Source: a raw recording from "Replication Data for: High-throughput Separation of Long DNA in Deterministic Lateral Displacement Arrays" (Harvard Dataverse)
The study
The authors drive purified, stained DNA of different lengths by pressure through PDMS micropillar arrays (deterministic lateral displacement) and test how DNA length, concentration and flow speed affect its sideways position. There are no cells or enzymes.

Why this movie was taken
It is one of many recordings, one per pressure, made at inlet or outlet with several lambda concentrations and a fixed ladder concentration. Here phage lambda DNA (48.5 kbp, 230 µg/mL) is mixed with a 0.25-10 kbp ladder (100 µg/mL) in 1x TE with Pluronic, at 1000 mbar (mean gap speed about 7400 µm/s), at the outlet region. Sample is fed in along one side, next to DNA-free buffer. Two grey panels show the same region simultaneously: left lambda (YOYO-1), right ladder (YOYO-3); this assignment and right-to-left flow are inferred. Panels are not registered and bleed-through is uncorrected. Pillars are unstained; pitch about 18 µm, gaps 2.8 µm, row shift 1/50. 10x, 1.6 µm/pixel; 220 consecutive frames, 51.7 ms apart, 50 ms exposure, from 24.27 to 35.60 s of a 60 s recording. Flow start is unknown. Moving DNA is motion-blurred and apparent pattern motion may be aliased. Contrast is fixed per panel (gamma 0.7); brightness is not comparable between panels.

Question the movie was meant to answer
Where across the array's width do the long and short DNA lie at the outlet under these conditions, and does this change over time?

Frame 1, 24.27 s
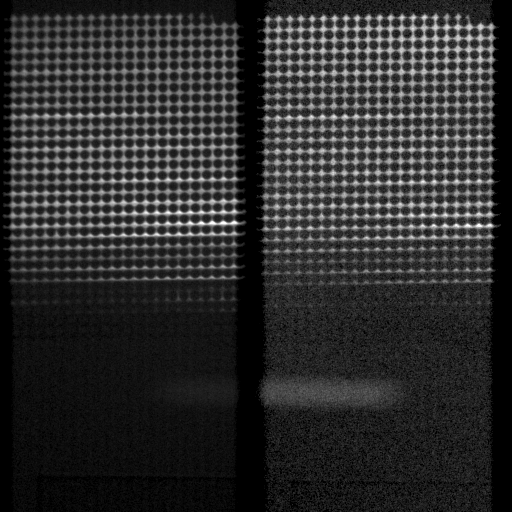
This is a cell-free sorting device in which DNA coils in TE are pushed through a forest of pillars. In deterministic lateral displacement, small coils zigzag with the mean flow, while coils above a critical size are bumped along the slightly tilted pillar rows. The standard empirical formula puts that size near 0.6 µm for rigid spheres here. A relaxed 48.5 kbp lambda coil, roughly 1 µm or more across, should exceed it, while most ladder fragments fall below it. DNA is soft, however: gap flow at about 7400 µm/s probably stretches coils. Related work puts lambda's overlap concentration near 100 µg/mL [PMC10893274], so at 230 µg/mL neighbouring coils should overlap. The movie asks where each population ends up under those conditions.

At the outlet, DNA already fills nearly nine-tenths of the roughly 30-row pillar array, leaving only a few rows of nearly DNA-free buffer, and its edge there is steep. Lambda is concentrated in bright streams between rows, about two-thirds of the way across, and falls off toward the opposite wall. If flow runs right to left, the rows slope toward the buffer, so this fits bumping. Ladder signal stays strong toward the far wall, suggesting that many short fragments were displaced less. It also has bright streams where lambda has them; ladder may be carried along with lambda, or lambda fluorescence may be bleeding through. Separation therefore looks partial at best.

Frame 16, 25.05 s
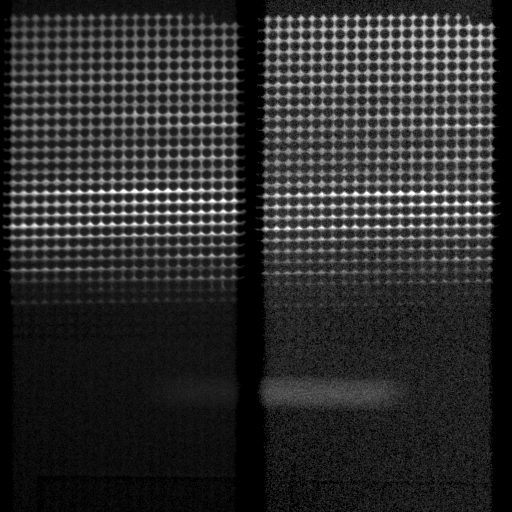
Lambda keeps its average place near the buffer-side edge, but its delivery there is uneven: the lanes between pillar rows carry changing loads. A few lanes are bright at first, then several neighbouring lanes brighten together on the presumed upstream side, and by 25.05 s about four bright lanes cross the whole view. These lie slightly deeper in the DNA stream than the initial brightest ones, but the pattern flickers too much to call this a lasting shift.

The patches move about half the roughly 360 µm view per frame, near 3.5 mm/s, so each can be followed for about two frames before new molecules replace it. Lanes bright along only part of their length are therefore concentrated patches passing through. In other work, concentrated long DNA forms viscoelastic waves in pillar arrays, and such waves interfere with sorting in these devices [PMC10893274]; crowded lambda probably creates similar unevenness here, though pulsing feed could contribute.

The ladder panel repeats the brightest lanes, so shared transport and bleed-through remain inseparable. Its strong signal toward the far wall persists, so separation remains partial.

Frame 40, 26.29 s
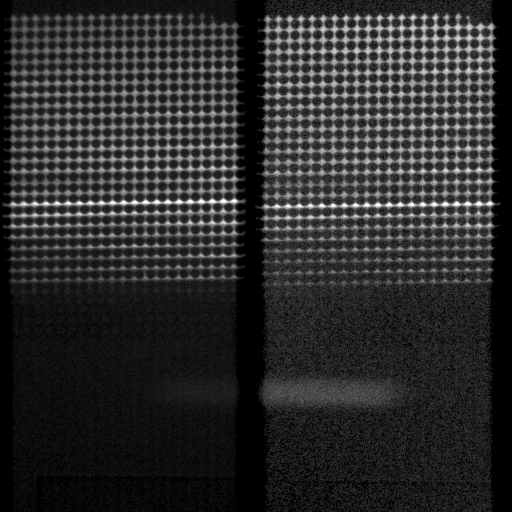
Lambda still leaves the array mainly in a band a few lanes wide inside the buffer-side edge, but its load shifts among those lanes within about 0.2 s, ending with one dominant lane one row nearer the buffer than the innermost bright lane at 25.05 s. The outer fringe is just as unsteady. It retreats by 25.20 s, thin streams run beyond several depleted lanes at 25.46 s, and a pulse at 25.72-25.87 s reaches one row farther still. The extra load then appears one lane after another away from the buffer until 26.03 s, and by 26.29 s the fringe ends sharply, about three rows short of that pulse.

Simple diffusion cannot do this: free lambda diffuses at roughly 0.5 µm²/s, so it would move under 1 µm in 0.2 s, against 18 µm per row. Whole patches probably arrive from upstream in different lanes, fitting collective, crowded or viscoelastic transport better than independent bumping, though feed fluctuations remain possible.

Ladder signal stays high toward the far wall and dims before the bright lanes, which still mirror lambda. The time-averaged partial separation has not visibly shifted.

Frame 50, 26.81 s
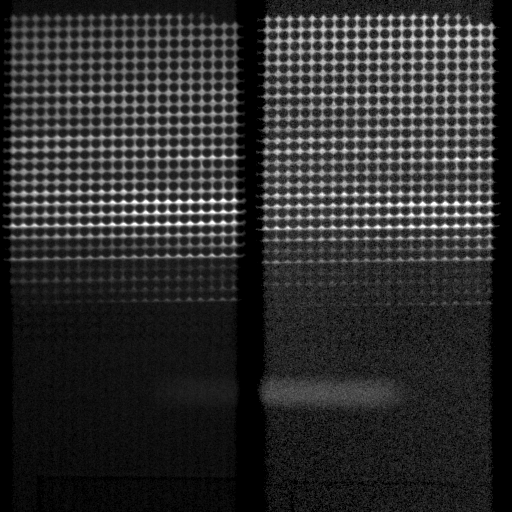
Lambda keeps arriving in short-lived, lane-confined patches. The single dominant lane of 26.29 s gives way to three comparably loaded lanes by 26.55 s, and at 26.81 s several lanes in the same band are brightest over the presumed upstream half, as if a new patch were entering.

The outer fringe gives the clearest sequence. A lane about two rows beyond the earlier edge lights faintly at its upstream end at 26.44 s, carries lambda across the whole view at 26.55 s, keeps it mainly downstream at 26.65 s and is nearly empty by 26.70 s. Front and tail both travel the same way, as right-to-left flow requires. At 3-5 mm/s, a pulse lasting 0.1-0.2 s would be roughly 0.3-1 mm long. By 26.81 s the lane is filling upstream again, beyond dim intervening lanes, so lambda is not spreading smoothly outward; crowded patches probably shift lanes upstream.

The ladder panel repeats even this outlying stream, consistent with bleed-through or co-transport, while ladder remains abundant toward the far wall. Average separation is unchanged.

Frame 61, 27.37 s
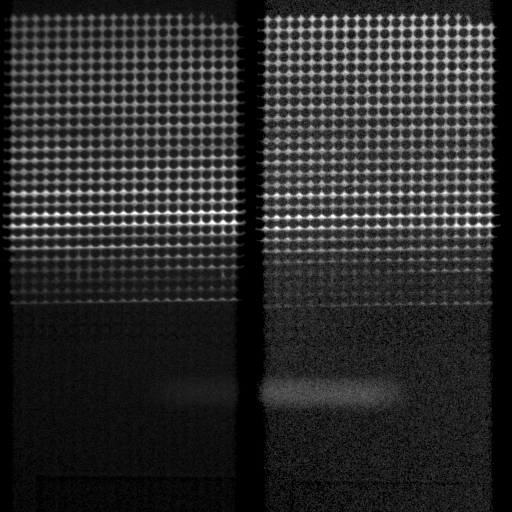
Lambda keeps streaming out in the same buffer-side band while its patches trade lanes. One lane stands out at 27.01 s, neighbouring lanes load upstream at 27.06 s, and two adjacent lanes carry most of the lambda by 27.37 s. Beyond them, a lane lit mainly upstream at 27.01 s is loaded across the view at 27.06 s and has faded by 27.17 s. The outermost stream also nearly vanishes, then returns across the whole view in the same row, so the boundary has not advanced.

Short bright links also flash in the gaps between successive pillars, and almost none stays in the same gap for two frames. They are therefore not strands held on pillars for long. They could be lambda strands crossing rows, or DNA briefly collected in the vortices between pillars, which in other work accumulate and shed DNA repeatedly [PMC10893274]. Most lane changes probably still occur upstream.

Ladder signal remains strong toward the far wall and still mirrors the brightest lambda lanes, so separation stays partial and its average unchanged.

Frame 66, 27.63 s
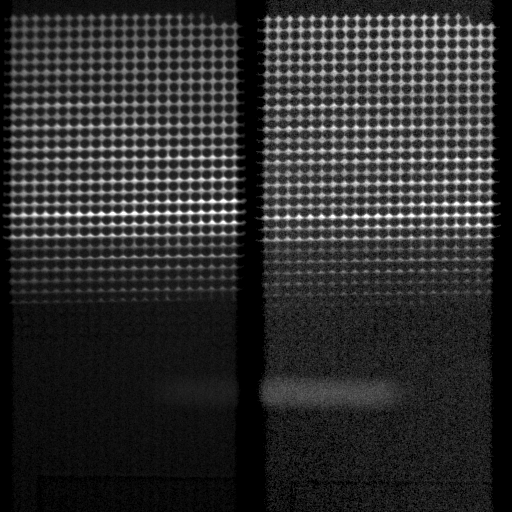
Lambda is now leaving over a wider part of the array, because new patches arrive in lanes deeper in the DNA stream while the buffer-side band stays loaded. Two lanes dominate until about 27.48 s, when their outer neighbour brightens upstream; that load lies mainly downstream at 27.53 s. At 27.58 s, several lanes toward the far wall light up upstream, and by 27.63 s some of these are brighter farther downstream, again fitting right-to-left flow. These patches were probably bumped less upstream, so lambda's sideways position varies from patch to patch, as expected if crowding rather than single-coil size governs it.

The outer fringe changes differently. Its isolated outer stream weakens as the depleted lanes inside it refill by 27.53 s, and by 27.63 s its upstream end is nearly empty, so the edge is retreating there by about one row.

The ladder panel repeats the deeper lanes, partly filling its earlier dim zone; bleed-through or shared transport could do this. Whether the broadening lasts is not yet clear.

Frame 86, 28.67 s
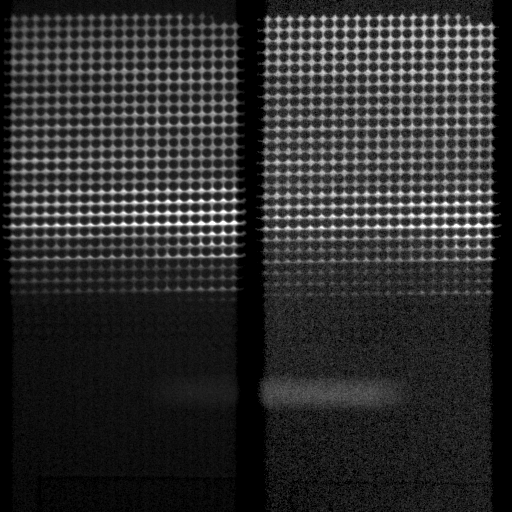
The broad exit of lambda did not last. From 27.63 to 27.73 s the deeper load appears in lanes successively nearer the buffer, and by 27.79 s the deep lanes are dimmer. A second deep load follows at about 28.31-28.46 s, again in lanes progressively nearer the band, and by 28.67 s lambda is packed into a compact band near the buffer. Lambda's sideways spread therefore fluctuates from patch to patch rather than drifting. Lanes loading in this order suggest patches with slanted fronts.

The newest patch is brightest upstream and reaches about two rows nearer the buffer than the strongly loaded lanes did at 27.63 s. Meanwhile the faint outer fringe thins: its outlying stream is conspicuous at 27.99 s, a weak pulse crosses two rows farther out at 28.25-28.41 s, and by 28.67 s the last row holds only a trace, at its upstream end. Load moving outward while the fringe retreats argues against simple spreading, and fits crowded coils being regrouped into different lanes upstream.

Ladder signal loses the deeper streaks along with lambda, as bleed-through or co-transport would produce, but stays strong toward the far wall. Separation remains partial.

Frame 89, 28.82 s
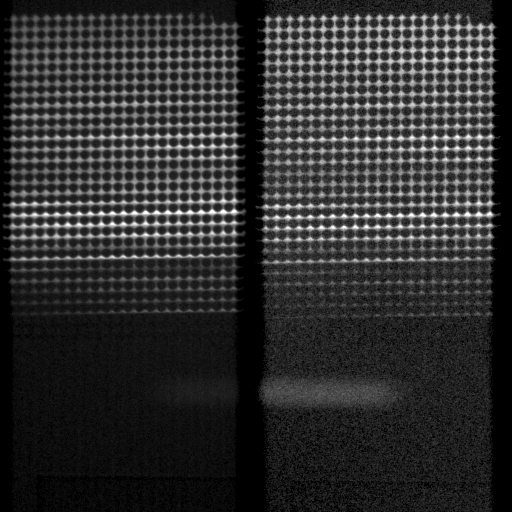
Lambda now spreads toward both sides at once, because fresh patches enter lanes well apart while the main band stays loaded. The fringe that looked ready to retreat at 28.67 s instead regains about two rows. Its new outermost lane shows only a trace upstream at 28.72 s, is lit along roughly the upstream third at 28.77 s and across the view by 28.82 s, supporting right-to-left flow. Meanwhile two or three lanes deep toward the far wall load upstream at 28.77 s and extend downstream by 28.82 s. The lanes between them and the main band stay dim, so patches were probably sorted into separate lanes upstream rather than spreading sideways here.

The fringe front covers the roughly 360 µm view in about two frames, at some 3-4 mm/s. That is about half the nominal gap speed, as expected because DNA slows in the wider spaces between gaps.

The ladder panel mirrors both sets of lanes, so bleed-through and co-transport remain possible. Separation is still partial, and lambda's position fluctuates without visible drift.

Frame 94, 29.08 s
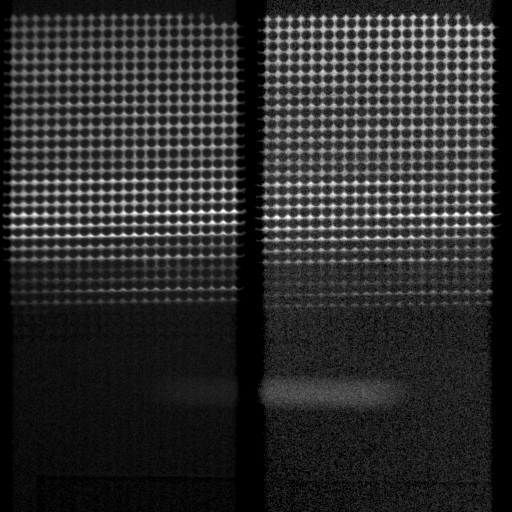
Lambda is drawing back from both extremes into its usual band near the buffer, mostly because newly arriving patches fill different lanes. On the far-wall side, the deep lanes load at their upstream ends in a rough sequence. The leading bright lane lies one or two rows nearer the main band at 28.87 s and again at 28.93 s, and joins the band's inner side by 28.98 s. Even one row per frame is about 350 µm/s sideways, far beyond diffusion. A dense patch with a slanted front, reaching successive lanes slightly later, would produce this without molecules crossing rows; that fits viscoelastic waves, though separate patches arriving by chance in this order could look the same.

At the fringe, the outermost lane drains upstream first, leaving only a downstream trace at 29.03 s, so the edge retreats one row. Meanwhile, a lane two rows further in loads upstream and then extends downstream at about 3 mm/s, again fitting right-to-left flow.

The ladder panel loses the same deep streaks but stays bright toward the far wall, so the average separation remains partial.

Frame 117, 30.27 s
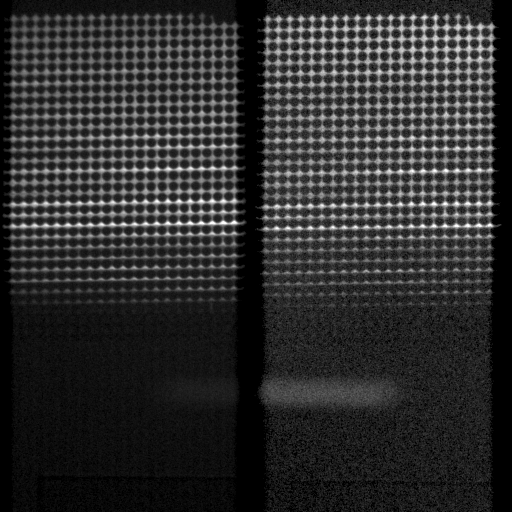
Lambda's buffer-side fringe swings from depleted to well filled while the main band stays within about a row of its usual place, so the outermost DNA varies most relative to its small load. By 29.50 s an isolated stream runs one row beyond the 29.08 s limit, across several dim lanes. It has almost gone by 29.65 s, when a lane about two rows further in loads upstream. Two more lanes join between that lane and the band by 30.06 s, and by 30.27 s the gap is filled by a ladder of lanes that mostly weakens toward the buffer. The gap fills from several separate lanes, which again suggests patches sorted upstream rather than lambda diffusing outward.

Deeper lanes again load in order toward the band: from 29.13 to 29.29 s the leading bright lane steps about five rows nearer the buffer, close to 0.7 mm/s, as another slanted patch front would. A deep lane also lights upstream at 30.06 s.

The ladder panel repeats the isolated stream and the refilled fringe, as co-transport or bleed-through would, yet stays strong near the far wall. The outer limit ends where it was at 29.08 s, so this is a fluctuation about a partial separation, not drift.

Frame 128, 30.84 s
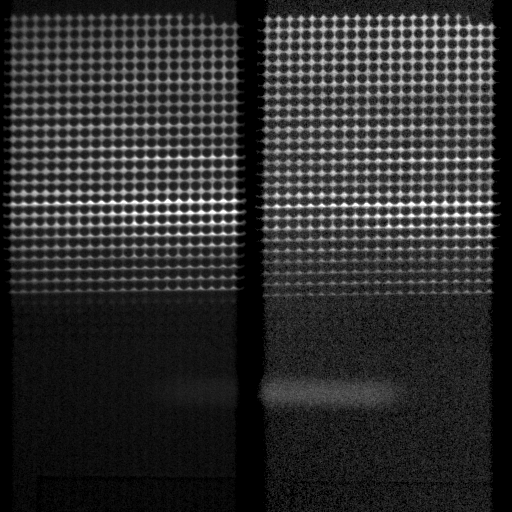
Lambda's main load moves back into the DNA stream by about two rows while its fringe reaches briefly farther out, so the whole stream is not simply being pushed sideways. The lane that dominates at 30.27 s shares its load with its inner neighbour by 30.48 s. At 30.58 s, a lane two rows deeper brightens at its upstream end, and by 30.84 s it is among the brightest, with dense lambda still entering adjacent lanes.

The fringe is mostly depleted by 30.58 s. A trace then appears upstream, one row beyond the 30.27 s limit; this pulse fills the upstream part at 30.63 s, lies downstream at 30.74 s and has gone by 30.84 s. A lane nearer the band makes the same passage, again supporting right-to-left flow at a few mm/s. Several fringe lanes then refill to a sharp edge about one row short of the earlier limit.

A changing balance of sample and buffer should shift all lanes the same way, so these opposite moves favour patchy, probably entangled lambda being sorted upstream. Ladder still mirrors the bright lanes yet stays strong toward the far wall, so separation remains partial.

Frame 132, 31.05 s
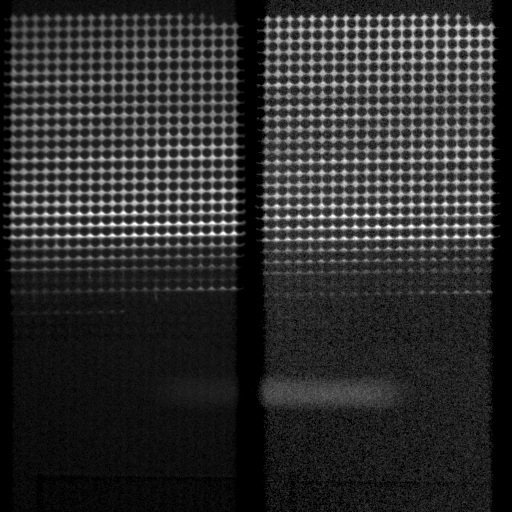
Lambda's main load swings back toward the buffer by one to two rows as a new patch takes over. The deep lane that dominated at 30.84 s holds its load mainly downstream by 30.94 s and has faded by 31.05 s, while the third and fourth bright lanes load upstream first. The inward move was therefore another patch passing through, not drift.

The fringe thins again, but one compact object, probably a single lambda molecule or small clump, travels alone two rows beyond the 30.84 s edge. It enters upstream at 30.94 s, and its motion-blurred streaks at 31.00 and 31.05 s lie almost end to end. This is the clearest support yet for right-to-left flow, at about 1.5-3.5 mm/s. It keeps to its lane for about 20 pillars, but with a 1/50 shift even zigzagging DNA could do so, and this doesn't prove bumping.

The ladder panel follows the bright lanes and stays strong toward the far wall, leaving separation partial; so faint a streak would be lost in its noise.

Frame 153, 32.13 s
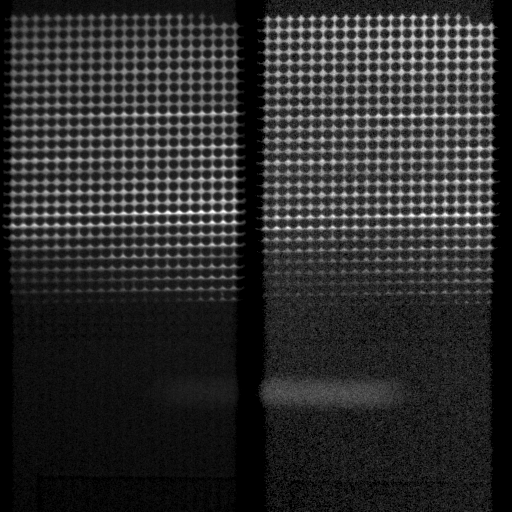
Lambda is spreading toward both sides again, as it did near 28.8 s, while its main band loses load. Its swings start earlier: several lanes inside the band load at 31.20 s, that deeper load fades by 31.41 s, and lambda is packed into about four adjacent lanes by 31.62 s. The band then thins to mainly one or two lanes at 32.13 s, when a separate stream lights about nine rows deeper, strongest upstream.

At the fringe, lanes depleted at 31.93 s now carry DNA over their upstream half, reaching one row beyond the 31.05 s edge there. Many neighbouring lanes fill together, so a broad patch is probably entering, unlike the isolated streams seen before. Another faint streak at 31.71-31.77 s, in about the lane of the earlier lone object, suggests occasional lambda molecules or clumps travel that far out.

The deep loads now come in a different order: lanes about five and eight rows inside the main lane brighten by 32.03 s, and only then, at 32.08 s, the lane nine rows deep. Patches therefore do not always reach lanes nearer the buffer last. The ladder panel repeats the deep stream yet stays strong to the far wall; separation remains partial, without lasting drift.

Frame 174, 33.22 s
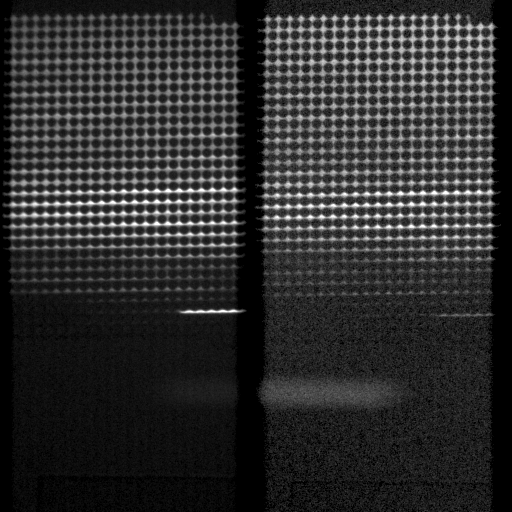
Lambda gathers again into a dense band near the buffer, while an unusually bright clump travels outside it. The deep stream at 32.13 s has gone by 32.34 s, and the thin one- or two-lane band becomes about six heavily loaded lanes by 33.22 s, with load added on both sides. The fringe drains by about two rows at 32.65 s, refills by 32.86 s and thins again, so still no lasting drift.

At 33.22 s the clump enters upstream, one row beyond the 32.13 s limit. Its sharp-fronted streak, about 100 µm long, implies roughly 2 mm/s or more if it is compact. It is far brighter than the lone objects at 31.00-31.77 s, so it is probably a tangle or aggregate of many lambda molecules, large enough to be bumped efficiently.

In the ladder panel the clump is weak: its ladder-to-lambda signal ratio is about a quarter of that in the main lanes, and clipping of the lambda signal can only make this ratio look too high. Bleed-through alone therefore cannot explain the lanes, favouring ladder carried there too, or ladder dye transferred to lambda; separation remains partial.

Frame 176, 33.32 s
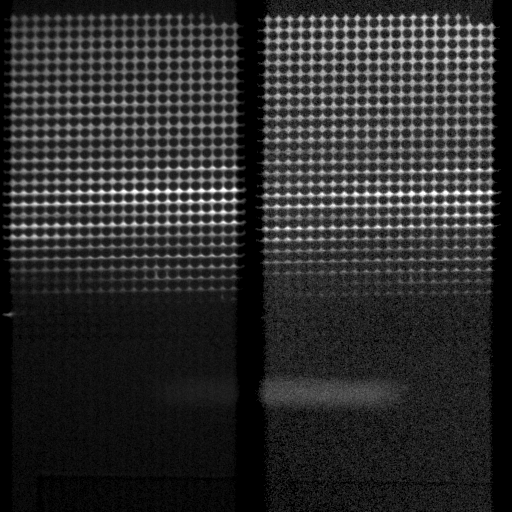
The bright lambda clump crosses the whole outlet view and leaves, now clearly a compact particle carried from right to left. Its 33.27 s streak begins almost exactly where the 33.22 s streak ended and spans about 270 µm in one 50 ms exposure. That gives roughly 5 mm/s, about 70% of the mean gap speed, so the earlier 2 mm/s was only a lower limit because the clump entered partway through that exposure. By 33.32 s only a trace remains at the downstream end. The clump follows one tilted lane for about 20 pillars, as bumping predicts, though this distance cannot exclude zigzagging.

Meanwhile, lambda patches change lanes again. The third of the six loaded lanes weakens and then refills upstream, while a lane two rows inside the band brightens upstream. Two fringe lanes also fill, but their outer limit hardly moves.

The clump stays faint in the ladder panel while the main lanes remain strong, again favouring real ladder there and partial separation.

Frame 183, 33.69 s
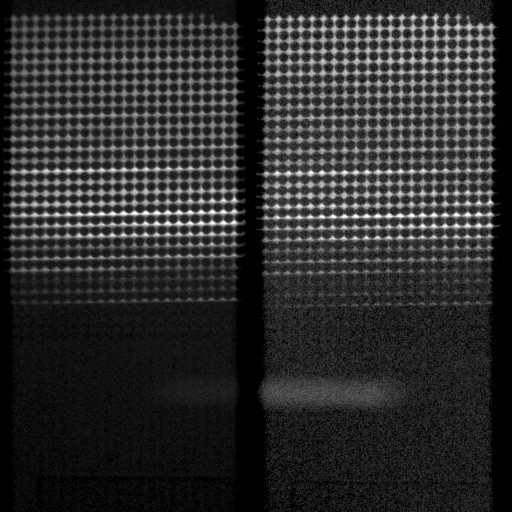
Lambda's load splits: most moves about two rows toward the buffer, while a smaller share appears two rows deeper than the old main lane. The lane that dominates at 33.32 s holds its load mainly downstream by 33.48 s and is dim by 33.58 s. A deeper lane begins loading upstream at 33.53 s, carries lambda across the view by 33.63 s and is already draining from its upstream end at 33.69 s, while two adjacent lanes on the buffer side become brightest. The lanes between stay only moderately loaded, so this fits separate patches routed upstream, not one band spreading or drifting.

At the fringe, the outermost lane loads upstream at 33.63 s and crosses the view by 33.69 s, one row beyond the well-filled edge at 33.32 s, while the two lanes just inside it stay dim. A faint streak one row farther out passes downstream at 33.53-33.63 s, probably a single coil or small clump.

This modest outer stream is visible in the ladder panel, although the brighter clump barely was. That favours short DNA carried with lambda, though dye exchange between molecules could contribute. Separation remains partial.

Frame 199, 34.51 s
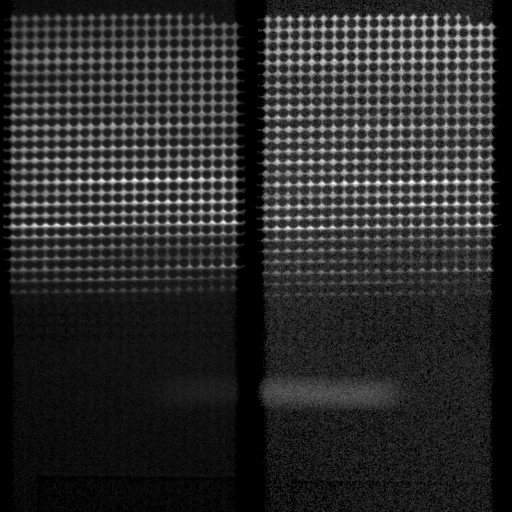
Lambda packs into a dense band, then splits again, with no lasting drift. From about 33.79 s a deep load appears in lanes successively nearer the buffer: two separate lanes roughly eight and ten rows inside the main lane are bright at 33.84 s, lanes four to six rows inside it about 0.1 s later, and it nears the band by 33.99 s. At roughly 0.8 mm/s sideways, this again looks like a patch with a slanted front. Neighbouring lanes in the main band then load from upstream, giving a heavy group of about four lanes by 34.25 s. That group weakens by 34.36 s, and at 34.51 s a lane about four rows deeper is bright over its upstream two-thirds while an outer lane stays loaded. Lambda is probably still routed upstream in discrete, crowded patches.

The fringe follows its own timing. Its outermost lane is lost by 34.10 s, faintly returns by 34.36 s and is gone again at 34.51 s, one row inside the 33.69 s limit. A lane two rows within that edge is meanwhile filling from upstream.

The ladder panel repeats the deep streams but stays strong toward the far wall, so separation remains partial.

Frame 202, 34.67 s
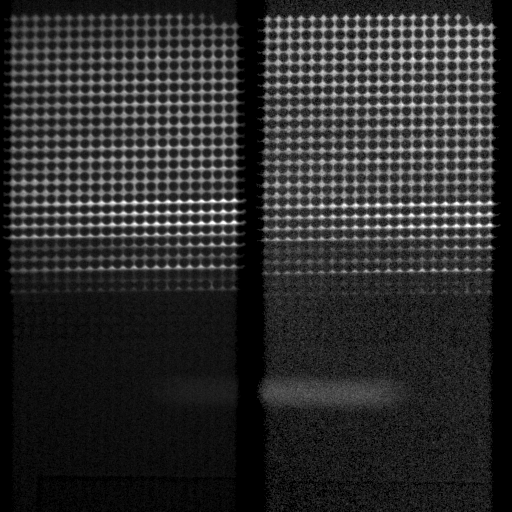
Lambda regroups into a dense band near the buffer as one patch leaves and another arrives in different lanes. The deeper lane that was bright at 34.51 s empties from its upstream end: its trailing edge moves about 160 µm downstream between 34.57 and 34.62 s, roughly 3 mm/s, and the lane has lost its excess by 34.67 s. The load stays in its own lane as it goes, so this is replacement, not lambda stepping sideways within view. Next, three adjacent lanes two to four rows nearer the buffer brighten upstream at 34.62 s and carry the new patch more than halfway across by 34.67 s, beside a fourth lane that began filling at 34.57 s.

The fringe lane seen filling at 34.51 s is now loaded across the view, while the row just outside it drains and the faint outer limit barely moves. Crowded lambda is probably being concentrated into particular lanes upstream.

The ladder panel mirrors these lanes but remains strong toward the far wall, so separation is still partial.

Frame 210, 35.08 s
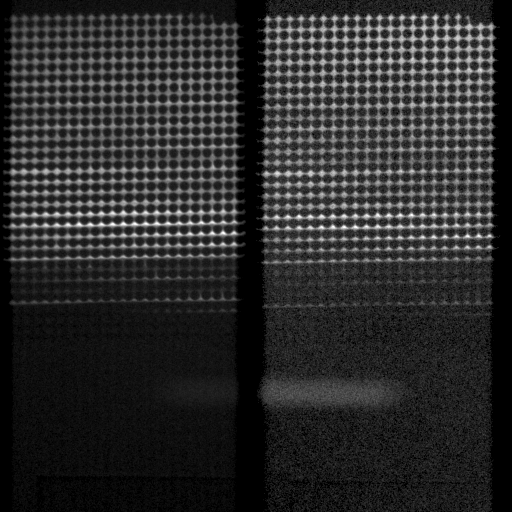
Lambda's dense band moves about two rows toward the buffer as new patches replace old ones, while a separate stream becomes established farther out. The patch seen entering at 34.67 s extends across the view at 34.72 s. By 34.82 s its load is spread over more lanes, and several deeper lanes brighten, mostly upstream at first. Their excess lies mainly downstream by 35.03 s and is nearly gone by 35.08 s, when lanes nearer the buffer are loading upstream.

The formerly bright fringe lane has drained by 34.82 s, yet the band fills the lanes just inside it and a new lane three rows farther out lights upstream. That outer stream crosses the view by 34.88 s and is still loaded at 35.08 s, making it at least several hundred micrometres long; a trace now enters one row beyond. Because dim lanes persist between stream and band, lambda was probably sorted into discrete lanes upstream.

The ladder panel faintly repeats the stream but stays strong toward the far wall, so separation remains partial.

